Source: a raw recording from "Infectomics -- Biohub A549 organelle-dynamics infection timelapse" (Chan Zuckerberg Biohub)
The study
The archive films live A549 human lung adenocarcinoma cells carrying fluorescent organelle reporters, in 3D over time on Mantis, a correlative label-free and light-sheet microscope, either uninfected or infected with Zika or dengue virus. With this marker, the conditions listed are an uninfected control (well B1) and dengue virus (well B2), nine fields each.

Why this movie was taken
It is one dengue field (MOI 5, well B2) from a collection recording cells and organelles during infection; it was not chosen for what it shows and may be uneventful. Top panel: light-sheet fluorescence, green = H2B (nucleus), magenta = CAAX (plasma membrane). Bottom panel: label-free phase of the same field, one plane. No channel reports which cells are infected. 44 frames, 28.1 min apart, from 4 h to 24.13 h after infection, taking the archive's 'hours post perturbation' as the first frame; 0.182 µm per pixel. The fluorescence is a projection that may not span the cells' whole depth, shown with gamma 0.7 and fixed contrast; the brightest parts can saturate. Bleaching, drift and focus are uncorrected. Fields of one well may overlap, so they are not independent replicates.

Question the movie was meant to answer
What, if anything, changes in the nuclei, plasma membranes and overall appearance of cells in a dengue-exposed well over this period, and does it differ from uninfected cells?

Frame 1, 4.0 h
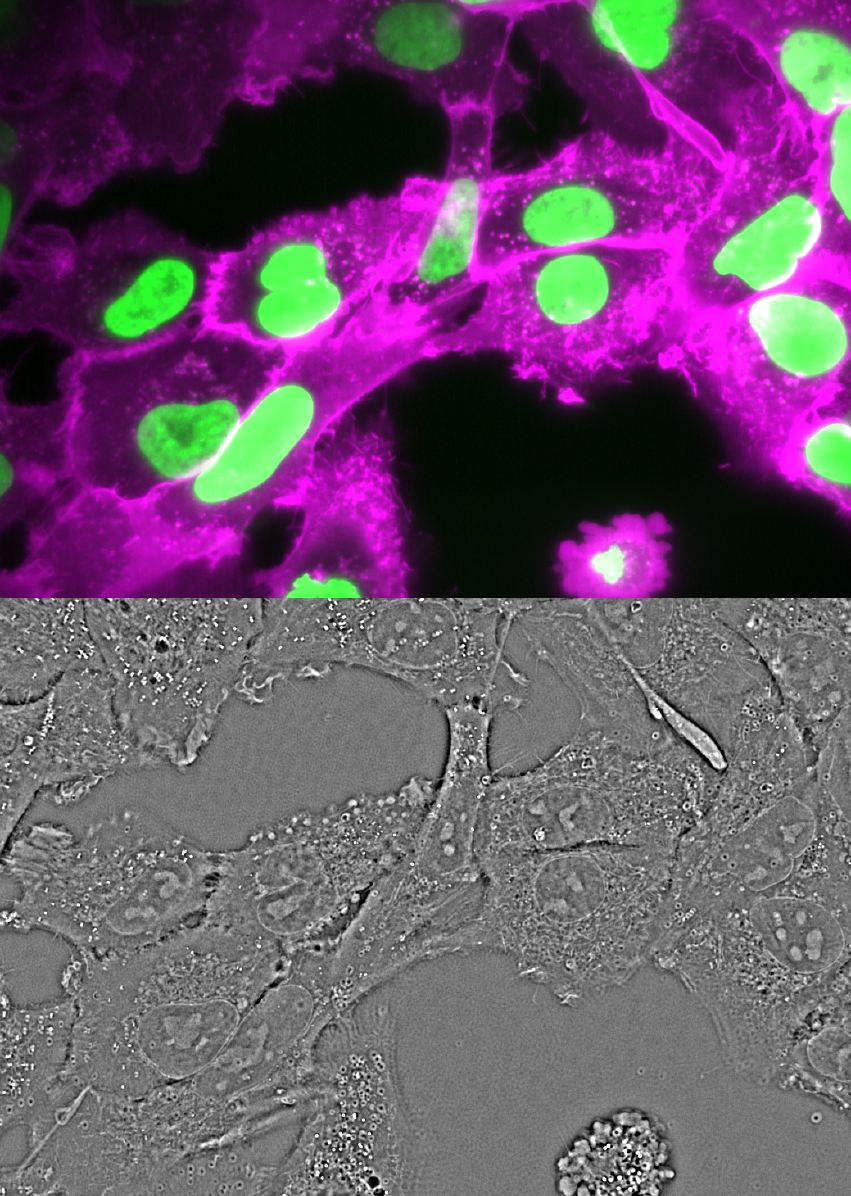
A549 cells are lung epithelial tumour cells that spread as a flat, loosely joined, motile sheet. H2B marks their chromatin, and CAAX, a lipid-anchored tag, marks the plasma membrane and some internal vesicles. Dengue is known to enter by endocytosis, fuse from acidified endosomes, and translate and copy its RNA on remodelled ER. Neither reporter sees those steps, so the film can only catch downstream effects on nuclear shape, division, adhesion, blebbing or death, and no single cell can be called infected.

At 4 h nearly all the cells look healthy and in interphase, with smooth, oval nuclei and prominent nucleoli in phase. One cell at the lower margin differs: the visible part of its H2B has a serrated edge, which could be chromatin condensing for division. CAAX concentrates where neighbours abut, in ruffles and fine protrusions at free edges, and in cytoplasmic puncta that are probably endosomes. The sheet is not confluent: cells border two large open gaps, and a narrow, stretched cell with an elongated nucleus bridges between neighbours. One nucleus is deeply cleft, or is two overlapping.

A rounded, isolated cell in the lower gap is covered in blebs. Its chromatin is compact but in one mass, so early apoptosis and a living cell blebbing because it is poorly attached are both possible.

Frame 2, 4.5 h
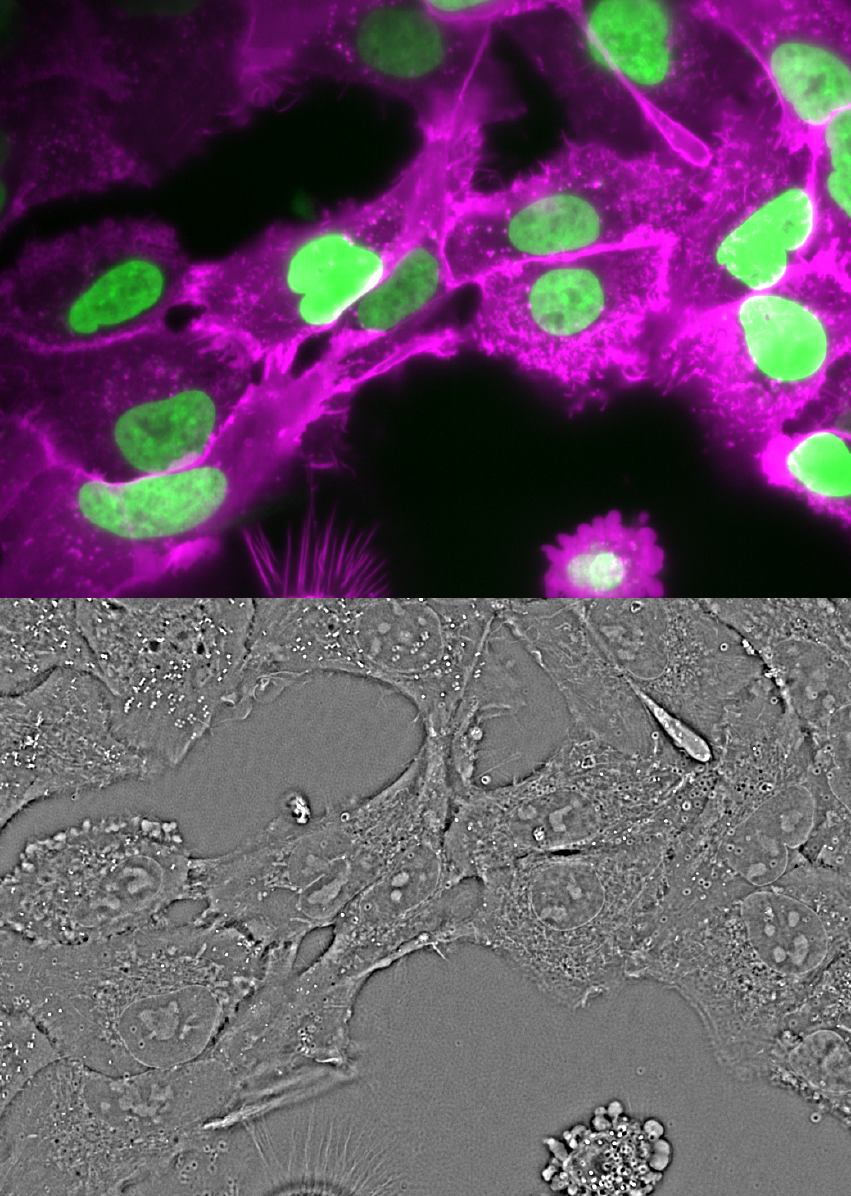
The sheet is remodelling through motility, and one cell at the lower margin has pulled in. Its broad, ruffled body has withdrawn, leaving a fan of CAAX-positive retraction fibres, membrane tethers that probably stay attached at old adhesion sites, and phase shows a rounded edge at their base. Mitotic rounding is the best fit, because this cell's partly visible chromatin already had a serrated outline at 4 h, probably early condensation. Its chromatin is now out of view, and interphase cells that lose adhesion leave similar fibres (PMC10165398), so detachment remains possible.

Elsewhere, the bridging cell's nucleus has slid more than 10 µm into the sheet, while the long nucleus at lower left has shifted, turned and curved around its neighbour, as nuclei do when squeezed and pulled by the cytoskeleton. Small slits have opened between cells. The cleft nucleus moves as a unit, favouring one lobed nucleus over two.

The isolated cell still blebs, with distinct, swollen blebs. Nothing here points specifically to dengue.

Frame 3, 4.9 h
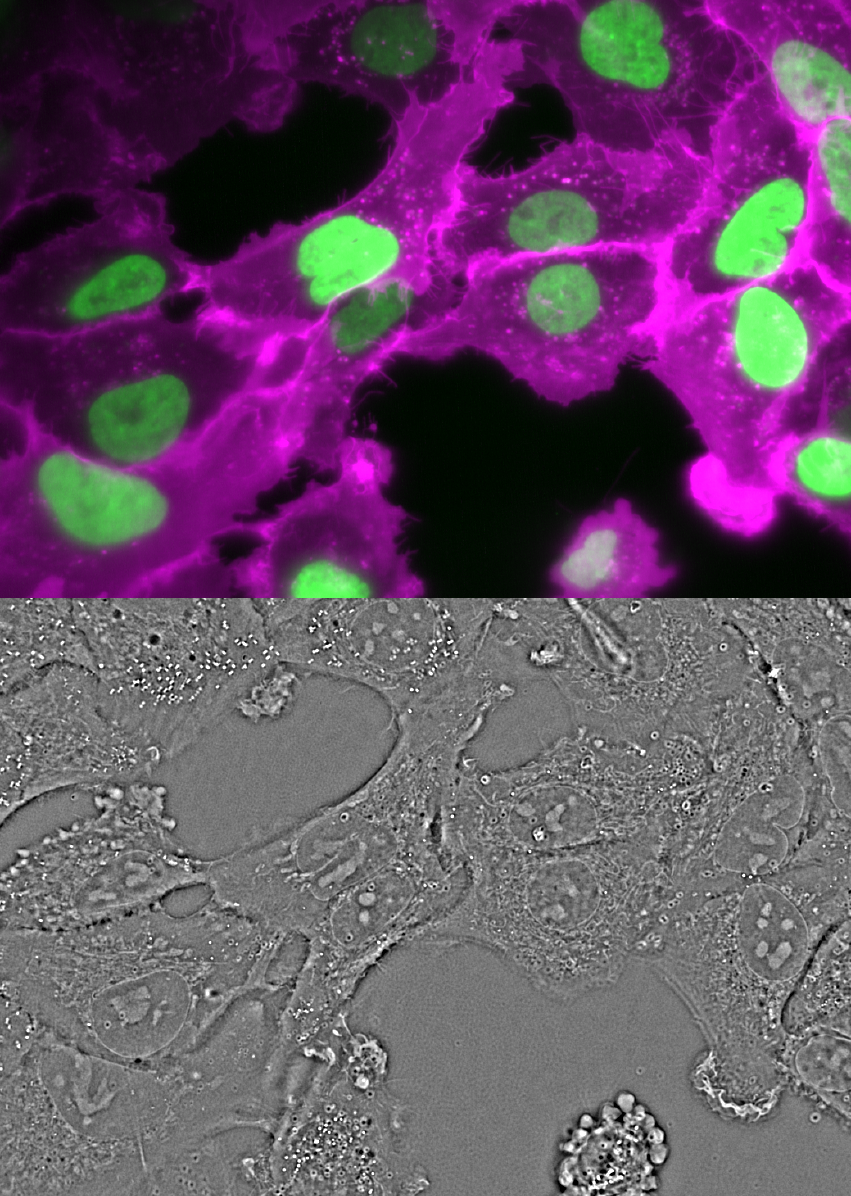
The withdrawn cell at the lower margin has spread back out. Its body now covers the ground where only retraction fibres lay, with a rough, finely spiked edge, a bulbous CAAX-rich lobe and part of a smooth-edged H2B nucleus. Adherent spreading argues against the detachment or death I left open. Mitotic exit fits, since retraction fibres are known to guide daughters back, but no chromosomes or sister nucleus were seen, so simple retraction and respreading remains possible.

Across the gap, a cell has pushed a long process along the free edge, ending in a thick, CAAX-rich ruffled tip, probably driven by actin. Its nucleus has lengthened along the same axis. The long, curved nucleus at lower left has broadened, suggesting that its squeezing was reversible.

CAAX now looks smoother with rounder puncta; a different sampled depth could explain that, so I would not call it membrane remodelling. The isolated cell still blebs. This is ordinary motility, without a recognisable dengue effect.

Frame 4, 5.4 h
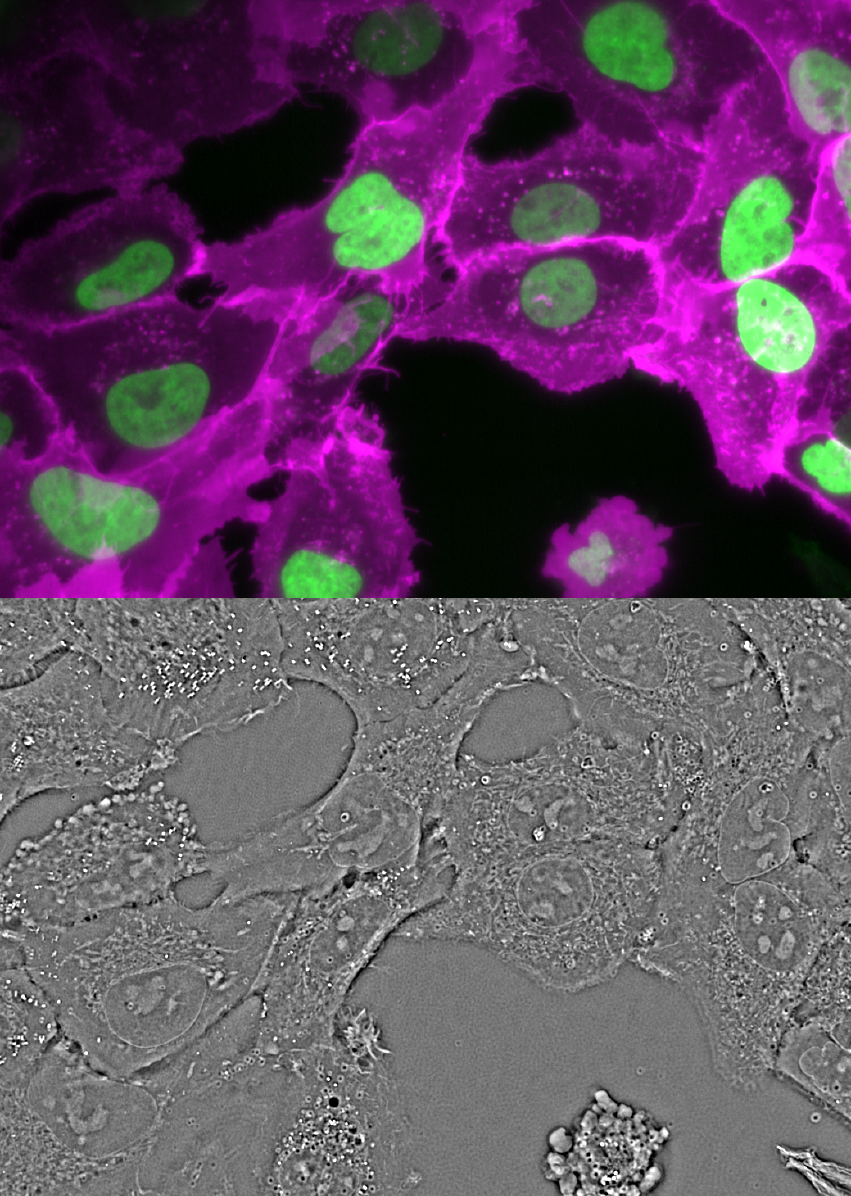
The sheet keeps rearranging by motility, and the process that crossed into the lower gap has switched from ruffling to spreading. Its thick, CAAX-rich tip is gone, leaving a broader, flatter lamella with fine spikes and no further advance. The ruffle probably collapsed as its actin disassembled, returning folded membrane to the cell surface.

Two cells have exchanged places at the bridge. The narrow cell that first spanned it has let its elongated nucleus slide about 25 µm down into the sheet since 4 h. The cell with the cleft nucleus is now the bridging cell, pushing into the upper gap and narrowing it while its rear attachment thins. Its nucleus has moved about 8 µm with the body and turned, separating from the narrow cell's nucleus. The cleft persists, strengthening the case for one deeply lobed nucleus.

The lower-margin cell remains spread, with spiky edges and a smooth-edged nucleus. No sister is identifiable, so mitosis remains unproven.

On the left, phase shows rounded, bleb-like beads along more of one cell's margin, a milder surface activity than in the still-blebbing isolated cell. Its nucleus is intact and uncondensed, so this need not be apoptosis or dengue damage.

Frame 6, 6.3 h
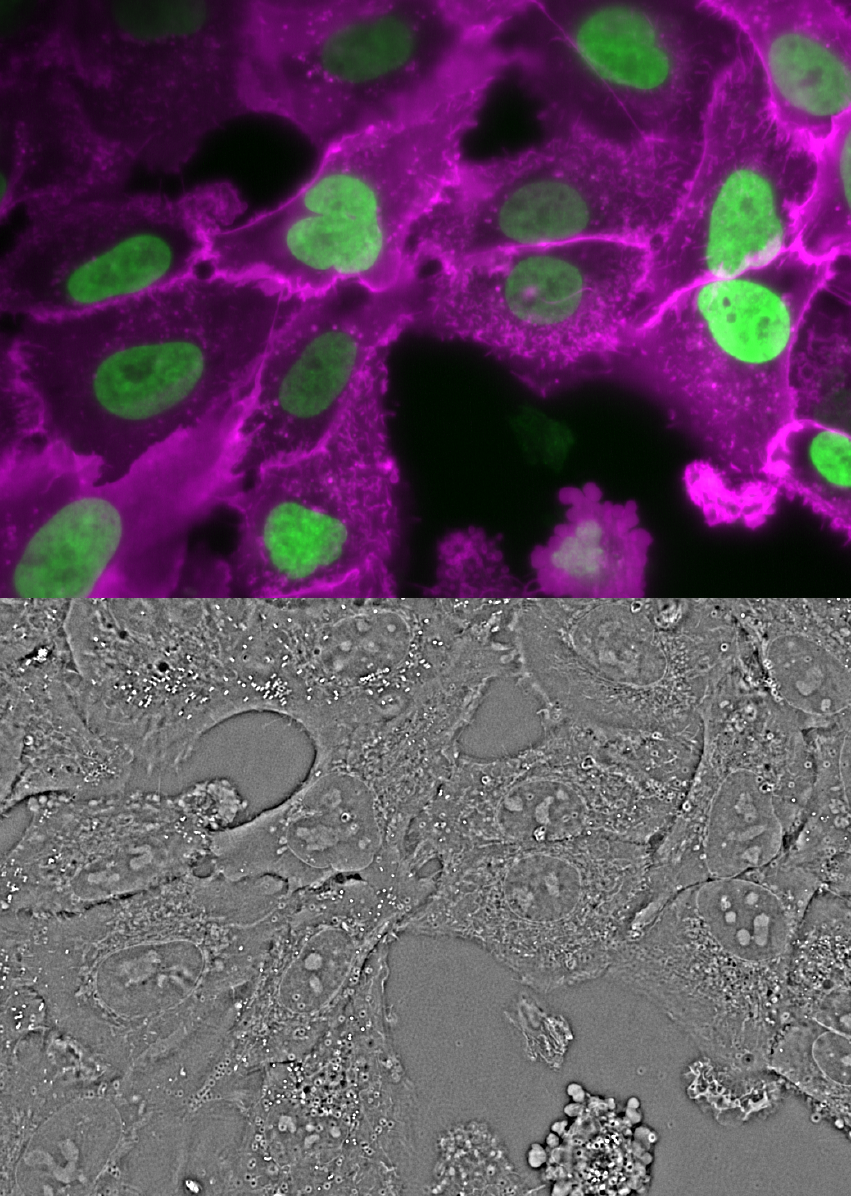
The free-edge cells are still exploring open space by switching between ruffling and spreading. The right-hand cell that had flattened its front has resumed ruffling: CAAX brightens first beside its neighbour, then in a thick, folded crest at the process tip, also seen in phase. This is probably renewed actin-driven lifting of poorly anchored membrane.

The bridging cell has moved several micrometres farther into the upper gap, carrying its still-cleft nucleus and shrinking the opening. Facing it, the beaded left-hand cell has lost most of its marginal blebs but keeps a cluster at one end. With its nucleus intact, this favours local, reversible cortical activity over apoptosis.

The lower-margin cell now shows one gently lumpy nucleus with nucleoli. A lobed contour is common in nuclei that have just re-formed, and it is softer than the serrated edge of 4 h, so the sequence still fits division at about 4.5 h. Without a visible sister it is not proven.

CAAX shows finer surface texture, possibly from a different sampled depth. The isolated cell still blebs; no dengue-specific change is apparent.

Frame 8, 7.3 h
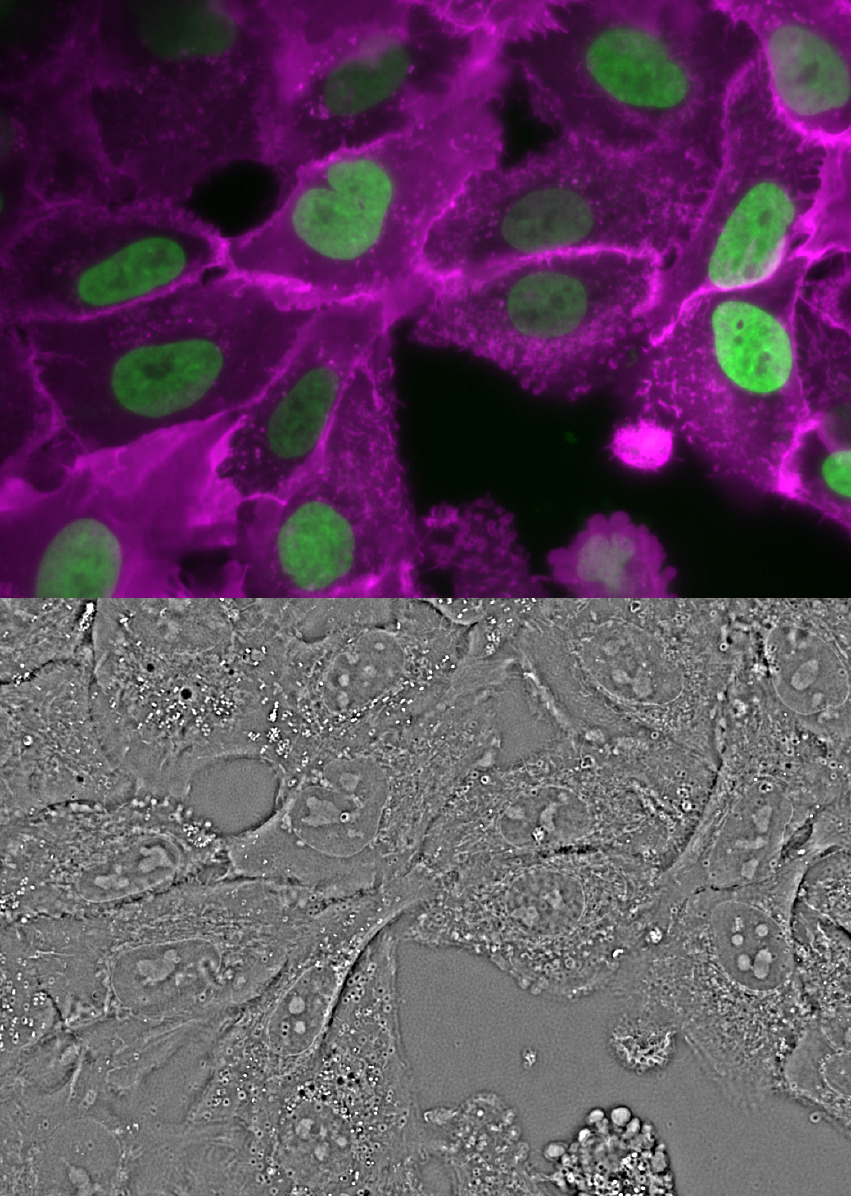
The sheet is closing its small upper gap by crawling. The bridging cell and its neighbours have narrowed it in both steps, leaving a small round opening. The bridging cell's nucleus has opened its deep cleft into a shallower, kidney-like notch, probably as cytoskeletal forces on the nuclear envelope shift. The lower-margin nucleus has gone from lumpy to a smooth oval while enlarging by about a tenth, as nuclei do early in G1, so this fits the cell having divided.

The right-hand cell repeats its edge cycle. By 6.8 h its ruffled tip had flattened into a spiky lamella; by 7.3 h a compact, CAAX-rich, crumpled patch appears farther along its free edge. A new ruffle is likely, though a shed membrane fragment is possible.

The left-hand cell loses its bleb cluster by 6.8 h, but beads line its margin again, supporting recurrent cortical blebbing with an intact nucleus. The isolated cell still blebs. None of this identifies dengue.

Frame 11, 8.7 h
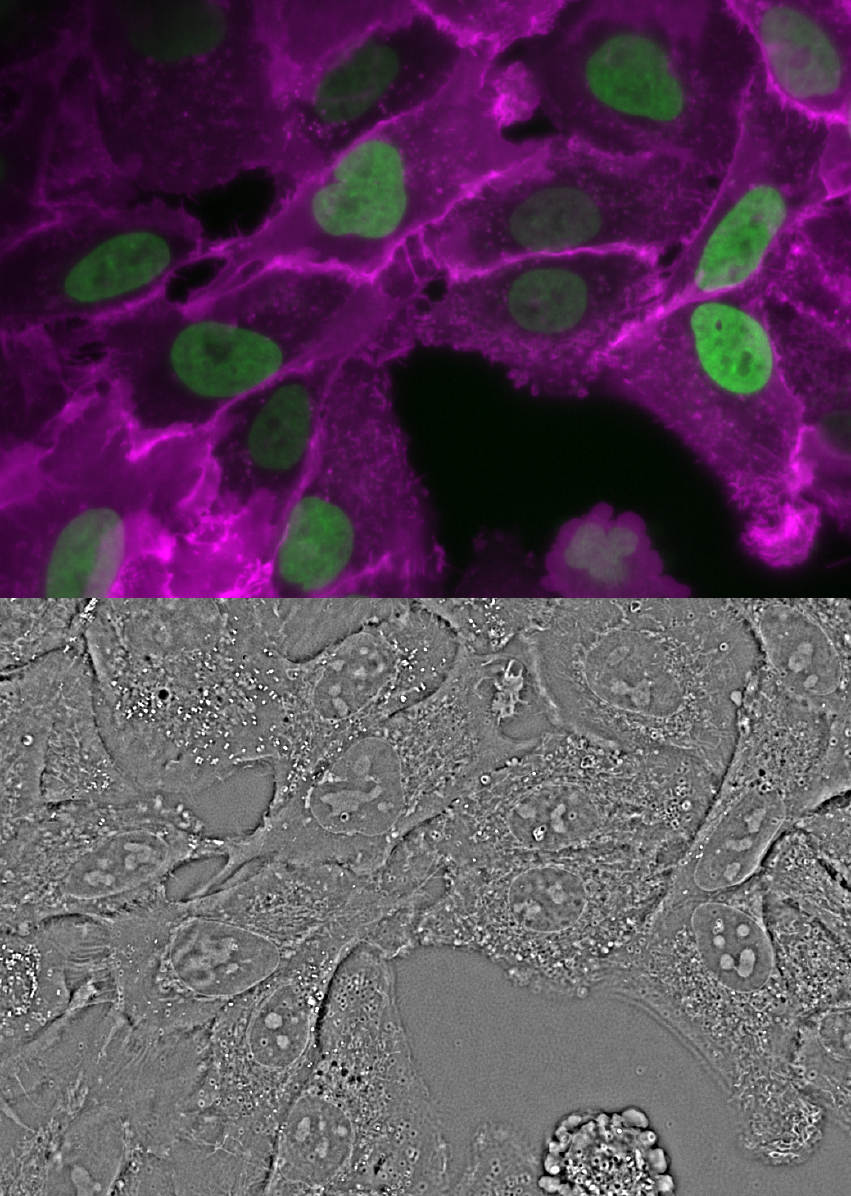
The sheet's closing movement has stalled as its cells change direction. The bridging cell's notched nucleus and body shift away from the small upper gap, while the cell below slides its nucleus about 10 µm along the sheet, roughly 7 µm/h. The gap narrows at 7.7 h, then becomes wider and irregular, and a second slit opens beside it by 8.7 h. Thin CAAX-positive strands span fresh pores at the junctions, probably adhesions stretched faster than protrusion can fill behind them.

The right-hand cell has lost its crumpled patch by 7.7 h, leaving a broad lamella. Its edge activity then concentrates at the opposite end, where a large curled ruffle forms by 8.7 h. This suggests a new leading edge; a shed fragment still cannot be excluded for the old patch. Another crumpled, CAAX-rich protrusion appears at the upper right opening.

The left-hand cell's beads have thinned again. The isolated cell still blebs, now around one lobed mass of H2B that is broader than at 4 h and has not broken up. Nearly five hours of blebbing without fragmentation argues for a living, poorly attached cell more than for apoptosis. Nuclei elsewhere remain interphase, with no recognisable dengue effect.

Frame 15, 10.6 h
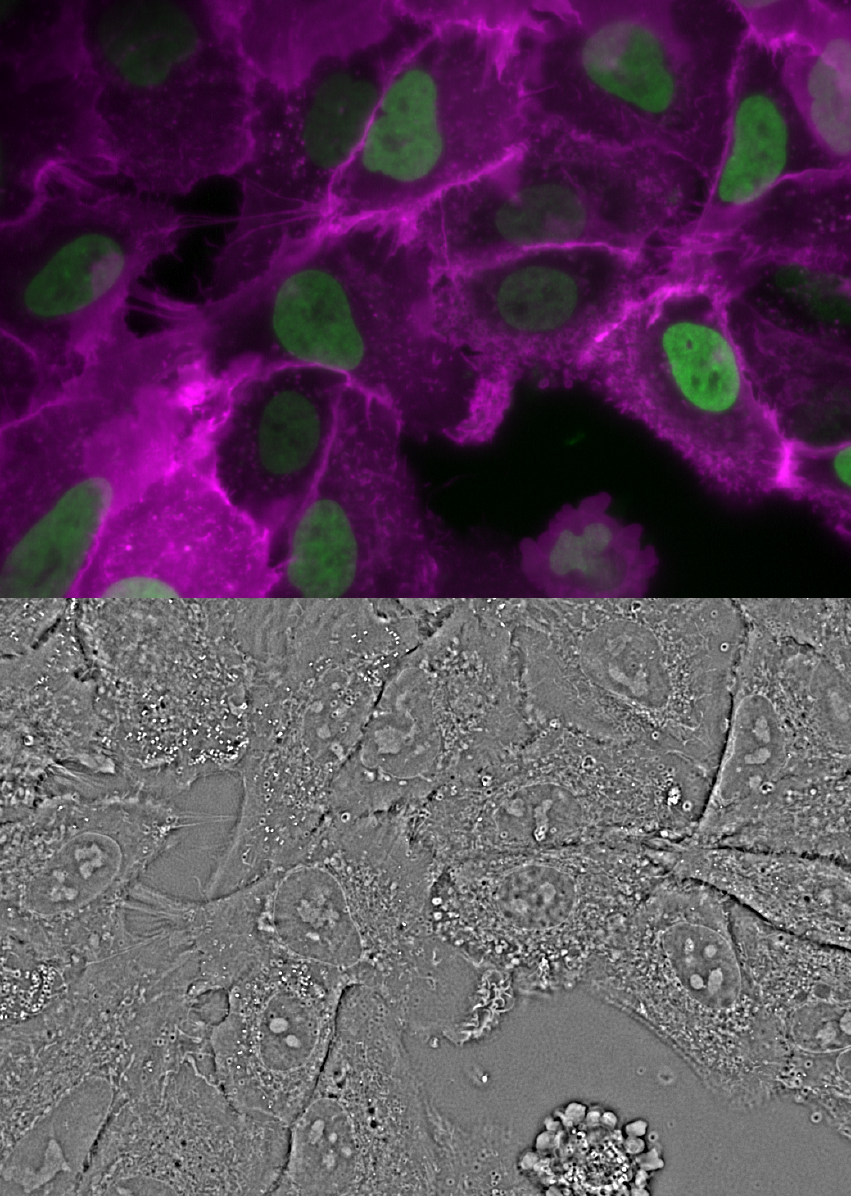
The sheet is moving by repeated front extension and rear release, and the bridging cell has now let go of its trailing attachment. Its notched nucleus moved about 14 µm with the body, while its tail thinned between the two left-hand openings. By 10.6 h the tail is gone, the openings have merged, and thin CAAX-positive retraction fibres cross them. Slow stretching and then quick release suggests adhesions giving way under actomyosin tension.

The cell below kept crawling the opposite way around it. Strands still spanned the widened junctional pores at 9.1 h, but its lamella had covered them by 9.6 h. A thick ruffle now projects from this region into the lower gap. A CAAX-rich cell also briefly overlapped a neighbour's nucleus, then pulled back.

The right-hand cell's curled ruffle vanished by 9.1 h, so my "new leading edge" was only transient. The isolated cell still blebs. Other nuclei remain interphase, with no recognisable dengue effect.

